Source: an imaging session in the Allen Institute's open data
# A slow tide in the uppermost inhibitory cells of visual cortex, in a mouse that works and then quits

A mouse watches stripes flash on a screen and licks for water when they turn from horizontal to vertical or back. It needs less than half a second to answer. Yet the inhibitory neurons at the very top of its visual cortex take several seconds to come round. As a group they climb while vertical stripes repeat and sink while horizontal stripes repeat, and they are still moving apart 15 seconds after the change. Inhibitory cells a tenth of a millimetre deeper show no such tide.

Halfway through the hour this mouse gave up on the task but kept running in bouts, so that effort and movement came apart. The cells' visual responses followed movement. Their signal for a change of stripes grew through the hour, whether or not the animal answered.

## The circuit and the experiment

Cortical inhibitory neurons, or interneurons, come in several families. From other work, PV cells restrain the cell bodies of excitatory neurons and SST cells restrain their dendrites. VIP cells mainly inhibit other interneurons, and neurogliaform cells spread slow inhibition near the surface. The mix varies with depth: layer 1 and the top of layer 2 are rich in neurogliaform and VIP cells, while PV and SST cells become common further down.

Here all families carried the calcium indicator jGCaMP8s, so any assignment to a family is a guess. The recording followed 511 cell bodies in primary visual cortex of one four-month-old male. They lay in eight planes, each 400 µm wide and imaged about 11 times a second. "Upper" means the 186 cells at 45–124 µm, and "deep" the 262 at 199–318 µm. Activity is given as ΔF/F, the percentage by which a cell's fluorescence exceeds its baseline.

This was an early training stage. A static grating appeared for a quarter of a second every three quarters of a second, repeating until it turned by 90°; gratings at 0° and 180° are taken to be vertical. Licking too soon postponed the change. For 32 minutes, the working period, the mouse caught 89 of 94 changes, though it also licked at 15% of repeats. It then caught 17 of 44, and in the last 19 minutes only 3 of 87. It had earned about 0.9 ml of water before it began to give up, so satiety is the likely cause.

## Upper cells drift with the orientation of the stripes

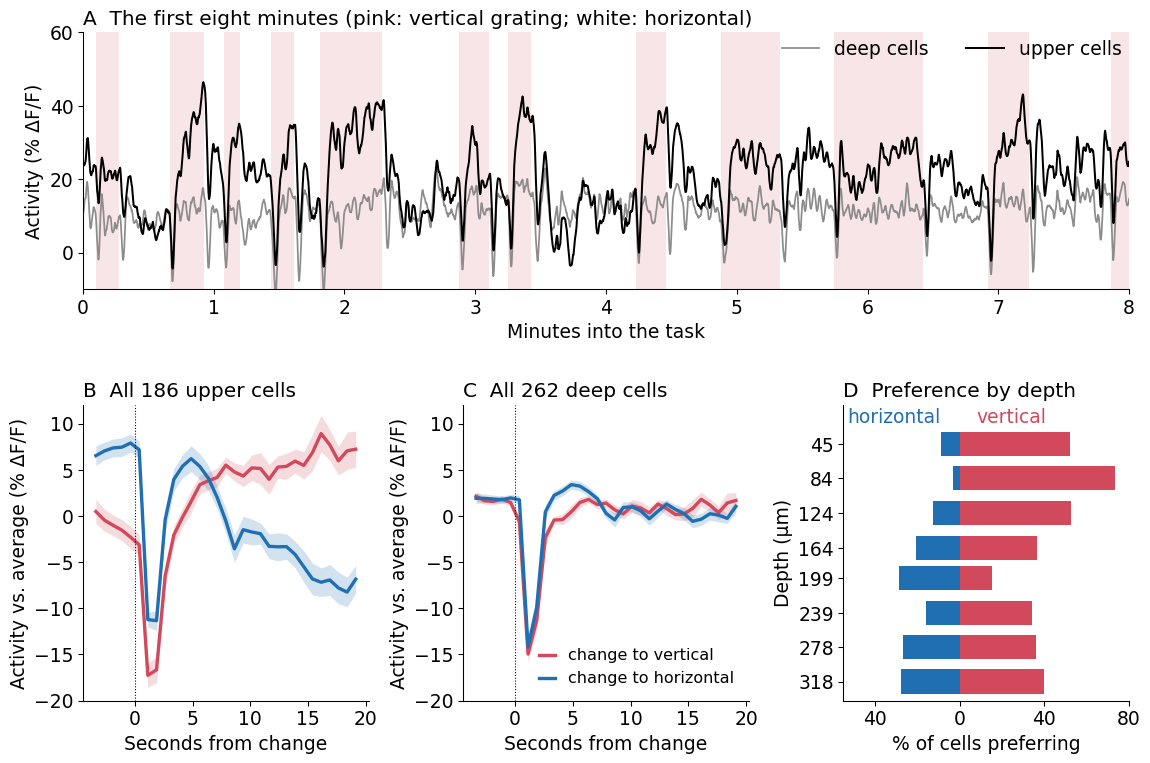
In the working period, once a grating had repeated for nine seconds or more, the upper cells averaged 32% ΔF/F under vertical stripes and 22% under horizontal ones (panels A and B). Of the 186, 112 were reliably more active under vertical and only 15 under horizontal. At 84 µm the count was 50 against 2. Deep cells also had preferences, but these were split 84 to 62 and cancelled in the average (C and D).

The upper population was slow. After a change, and the sharp dip that came with drinking, its level reflected the old orientation until 6.5 seconds had passed (95% interval 5.2–7.3). Vertical-preferring upper cells, chosen on separate trials, crossed over at 4.6 seconds. Deep vertical-preferring cells crossed at 1.7 seconds, and deep horizontal-preferring cells at 1.0. Slowness was not a property of every upper cell, since the few that preferred horizontal crossed at 1.3 seconds.

A sluggish indicator is an unlikely cause, because the slow cells dimmed about as promptly as deep cells when the mouse stopped to drink. The mouse ran at nearly the same speed under the two orientations (26 and 25 cm/s) and licked equally often. It slowed a little more at horizontal flashes, but allowing for running and licking removed less than a tenth of the difference. The tide appeared in each third of the working period, and it was more than twice as large in cell bodies as in the surrounding mesh of fibres, the neuropil.

The tide should not be called a memory. A cell group's level before a change predicted its level four seconds later only weakly, in upper and deep cells alike (correlations of 0.2 to 0.3). Part of the lag may come from a passing boost after turns to horizontal, which deep cells shared. Nor did the tide's height predict mistaken licks.

After the mouse gave up, the difference between orientations at matched times fell from 7.2 ± 1.5 to 0.1 ± 1.8 percentage points. Much of that loss came with standing still. Running bouts retained an uncertain 3.8 points, not reliably less than during work. The vertical-preferring upper cells kept about two-thirds of their difference while the mouse ran and none while it stood, so the tide may need movement more than engagement.

What might drive it? In other work, VIP cells are suppressed by strong gratings and favour weak vertical stripes drifting from front to back (Millman and colleagues, 2020). Another superficial family, the Sncg cells, is consistently suppressed by visual stimuli (Bugeon and colleagues, 2022). My guess is that the tide is a slowly accumulating suppression of such cells, stronger under horizontal stripes. The brief spells without stripes give mixed support. Vertical-preferring upper cells brightened by 28% when the flashes ended, unlike deep cells, but unselective upper cells also rose by 22%. Before the first flash, the vertical-preferring cells were only 4% brighter than early in the task. An orientation-dependent shift in arousal or eye movement remains possible, as the eye was not examined.

## Running sets the response to a repeated flash, and effort adds little

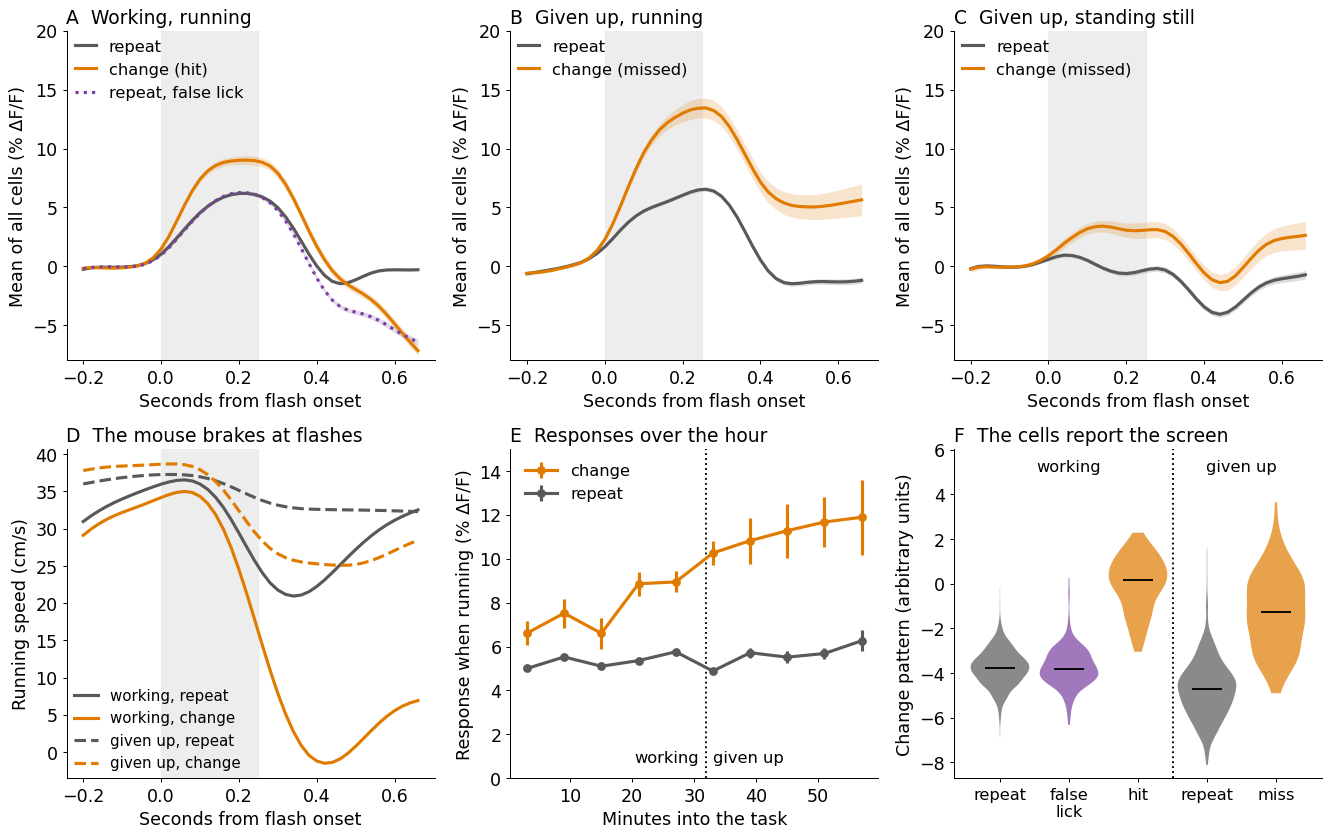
While it worked, the mouse braked at most flashes, losing 14 of its 36 cm/s and then speeding up for the next (panel D). After it gave up, it lost only 4 cm/s. Braking began to fade a few minutes before the misses started, so the legs gave early warning of waning interest.

The interneurons' average response hardly registered this transition. A repeated flash raised it by 5.3 percentage points when the mouse was working and by 5.5 when it had given up but was running (A and B). The same cells responded in both periods, with response sizes correlated at 0.83. Braking itself contributed little, as flashes without it still gave 4.7 points.

Standing still made a far greater difference. The mean response fell to 0.1 points (C). During late running, 427 cells were excited by a flash and 8 were suppressed. During stillness in that same period, 68 were excited and 183 were suppressed. Background activity moved the same way: 87% of cells were reliably more active with running and 4% less, and the median cell was 23% brighter.

Locomotion is known to recruit VIP, SST and PV cells together during visual stimulation (Pakan and colleagues, 2016). The probable mechanism is a combination of neuromodulators, such as acetylcholine, and stronger drive from excitatory neighbours. Stillness did not shut vision out. A repeat then lowered upper cells by about one point and raised deep cells by as much, and a change still evoked 3.5 points. Running and the arousal that accompanies it cannot be separated here.

## The change signal grows through the hour and outlasts the mouse's interest

A newly turned grating evoked a larger rise than repeats of that same grating in 38% of cells, and a smaller one in 10%. About a fifth of all cells gave the extra response for turns in both directions. The first quarter-second of activity was enough to tell changes from repeats on held-out trials with a score of 0.99, where 0.5 is chance and 1 is perfect.

That pattern survived the loss of interest. The readout learned during work still scored 0.95 on 109 later changes that drew no lick (F). The average response even increased. With the mouse running, changes evoked 6.8 points in the first 18 minutes and 11.6 in the last 18, while repeats went only from 5.2 to 5.8 (E). The surplus for a change thus more than tripled. Deep cells also grew about a third brighter, through drifting focus or a changing state, but the surplus still tripled when measured against the brightness of the moment.

The growth was gradual and began while the mouse was still succeeding. It remained after allowing for speed and for the number of preceding repeats. Around the time of giving up, hits and misses evoked much the same response (10.4 and 9.9 points), so the growth followed elapsed time more closely than the outcome of a trial.

The mouse evidently still saw many of these changes. When running, it slowed by 12.5 cm/s at changes it failed to lick for, three times as much as at repeats. Its failure probably lay in motivation, downstream of this circuit.

The simplest source of the change signal is adaptation: inputs tuned to the repeated grating tire, and a new grating recruits rested ones. Why the signal grows is less clear, since stronger adaptation alone would shrink the response to repeats. One guess is that, as thirst ebbs, the cortex both responds more strongly and adapts more.

## Mistaken licks carry no trace of an imagined change

If a false lick arose because visual cortex briefly mistook a repeat for a change, these cells should show something of the change pattern beforehand. They showed none. On 222 false licks the change readout scored 0.50, exactly chance, and the mean flash response was ordinary, at 5.2 points (A and F). Yet these licks were timed like real detections, coming a median 0.46 seconds after the flash against 0.45 for hits.

Activity before the flash gave a weak forecast of a false lick, scoring 0.64. The animal's recent running, licking and stimulus history did about as well, at 0.63. At 0.2–0.3 seconds after the flash the cells scored 0.74, but behaviour scored 0.86 because the mouse was already braking hard. Adding the cells to behaviour brought no improvement.

The likely reading is that each flash prompts the mouse to prepare a response, which sometimes escapes as a lick. That decision seems to be made elsewhere and to reach these interneurons along with the movement. Excitatory cells were not recorded and might tell a different story.

## Neighbouring cells disagree about where the stripes fall

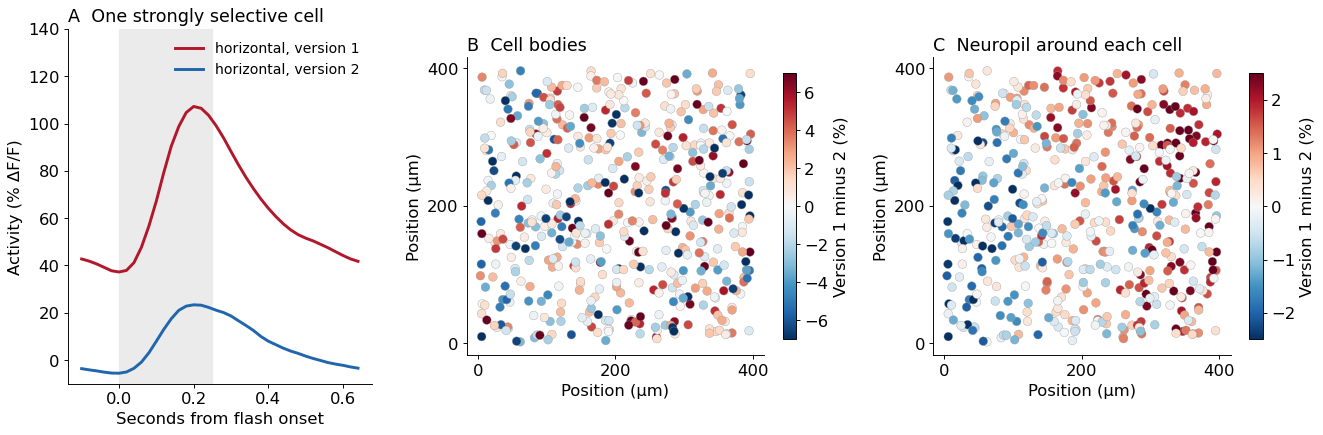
Each orientation came in two versions, rotated 180° from one another, which presumably put the light and dark bars in different places. The task never asked the mouse to distinguish them. Interneurons are often described as broadly tuned cells that pool their neighbours, so they might be expected to ignore the difference too.

Instead, the flash responses of 219 cells (43%) distinguished the two horizontal versions (panel A). That is as many as distinguished horizontal from vertical (207). The population identified the horizontal version on more than 99% of held-out flashes, and the cells' preferences persisted into the second half of the session (correlation 0.84). Only 75 cells distinguished the two vertical versions, though the population still identified them on 93% of flashes. Mice move their eyes mostly sideways, which would blur the position of vertical bars and spare horizontal ones. This is a plausible but untested reason for the gap.

The inhibitory neuropil formed a smooth map, favouring one horizontal version on one side of the field and the other version opposite (C). A simple gradient across the cortex accounted for 35% of its variation, although the map was weak or absent in the top two planes. Among cell bodies the gradient accounted for 1%, or 9% if contaminating neuropil light was left in (B). Selective cells in different planes but within 50 µm sideways agreed on their favourite 51% of the time, no better than a coin toss, or 59% with that light left in. Selective patches of neuropil agreed 78% of the time.

The gradient probably reflects the map of visual space, or the patches of light-preferring and dark-preferring cells known in mouse visual cortex (Tring and colleagues, 2022). Each interneuron appears to draw its own biased sample of inputs, so that the map emerges clearly only in the sum of many fibres.

Fluctuations unexplained by the stimulus or running were shared widely. Moving from within 50 µm to beyond 300 µm sideways lowered the correlation between cells only from 0.10 to 0.08, which suggests a diffuse common input. Pairs of upper cells in different planes correlated at 0.16, deep pairs at 0.07 and mixed pairs at 0.08. That gap depends on how much neuropil light is removed, and vanishes if none is (0.24 for upper pairs, 0.28 for deep), so it is weak evidence that the upper cells form a separate sheet.

## Reward quiets the network, and stopping explains only part of it

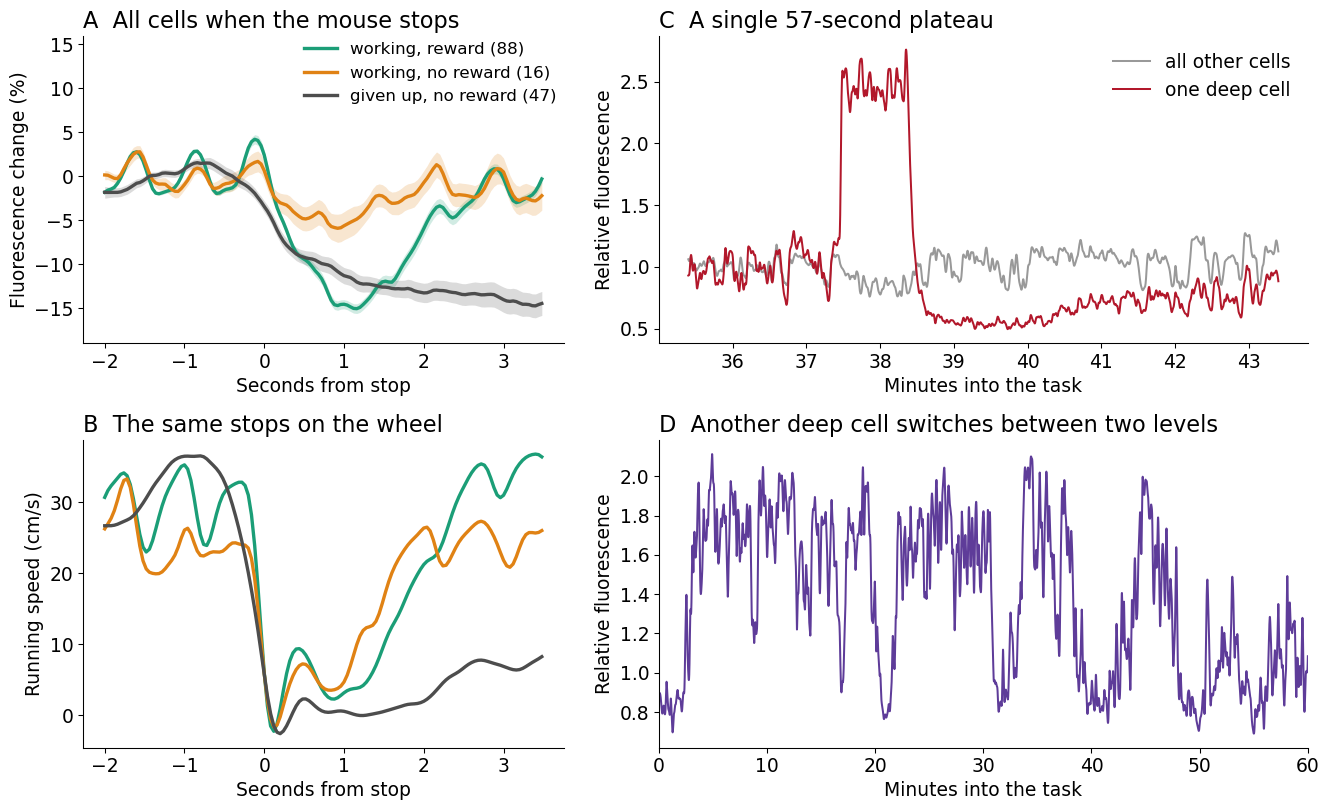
In an auditory task, reward activates most VIP cells across the cortex, including visual cortex (Szadai and colleagues, 2022). Here, in the second or two after a rewarded change, 465 of 511 cells became less active. Only 21 became more active, 11 of them in the deepest plane. None of those rises was evident before neuropil light was subtracted, so even they are doubtful.

The mouse halted to drink, and fluorescence dropped by 13% at 88 rewarded stops, recovering as running resumed (panels A and B). Halting can do nearly as much, since 47 longer, lick-free stops after the mouse gave up brought a drop of 11%. But during work, 16 unrewarded stops, nearly all at false licks and from a somewhat slower run, brought only about 4%. Across the working period, the cells' usual dependence on speed predicted about two-fifths of the dip at reward. The dip also shrank to 4% at 12 rewarded stops late in the session.

Withdrawal of locomotor drive therefore probably supplies part of the fall. My guess is that the rest reflects a brief drop in arousal when a thirsty animal gets its water, although movement of the tissue during drinking could contribute.

## Two deep cells keep their own time

One cell at 318 µm behaved ordinarily for 37 minutes. Within a second or two it then jumped to 2.4 times its previous brightness and stayed there for 57 seconds (C). Afterwards it fell to just over half its former level, barely followed running for more than a minute, and recovered over about five minutes. The surrounding neuropil did not brighten and no other cell came close, which argues against movement of the tissue.

The episode resembles barrage firing, in which an interneuron accumulates excitation and then fires on its own for a long spell. This has been induced in neurogliaform and fast-spiking cells in slices, and in neurogliaform cells of anaesthetised mice (Suzuki and colleagues, 2014). A spontaneous barrage is my guess here, but calcium alone cannot prove that the cell was spiking. The plateau also coincided with the population's quietest minute, when the mouse barely ran, so the cell may have been responding to an unusual state of the animal.

A second cell in that plane alternated between two levels, one about 1.7 times the other (D). It had seven or eight high spells lasting from one to nine minutes. These were unrelated to running speed or orientation (correlations of 0.03 and 0.06). A slow intrinsic conductance or an unmeasured neuromodulator could produce such switching.

## What this circuit appears to do

In this one mouse, interneurons in the upper visual cortex worked on several timescales at once. Within a quarter of a second they reported the stripes, their position and whether they had changed, regardless of what the animal then did. Within a second their overall activity followed running and dipped at reward. Over ten seconds or more, while the mouse worked, their uppermost tier drifted with the orientation on the screen. If those upper cells are mainly neurogliaform, vertical stripes would gradually damp the inputs arriving on dendrites in layer 1. If they are mainly VIP cells, the same tide would gradually release excitatory neurons from inhibition. Their molecular identity would help decide between these opposite outcomes.

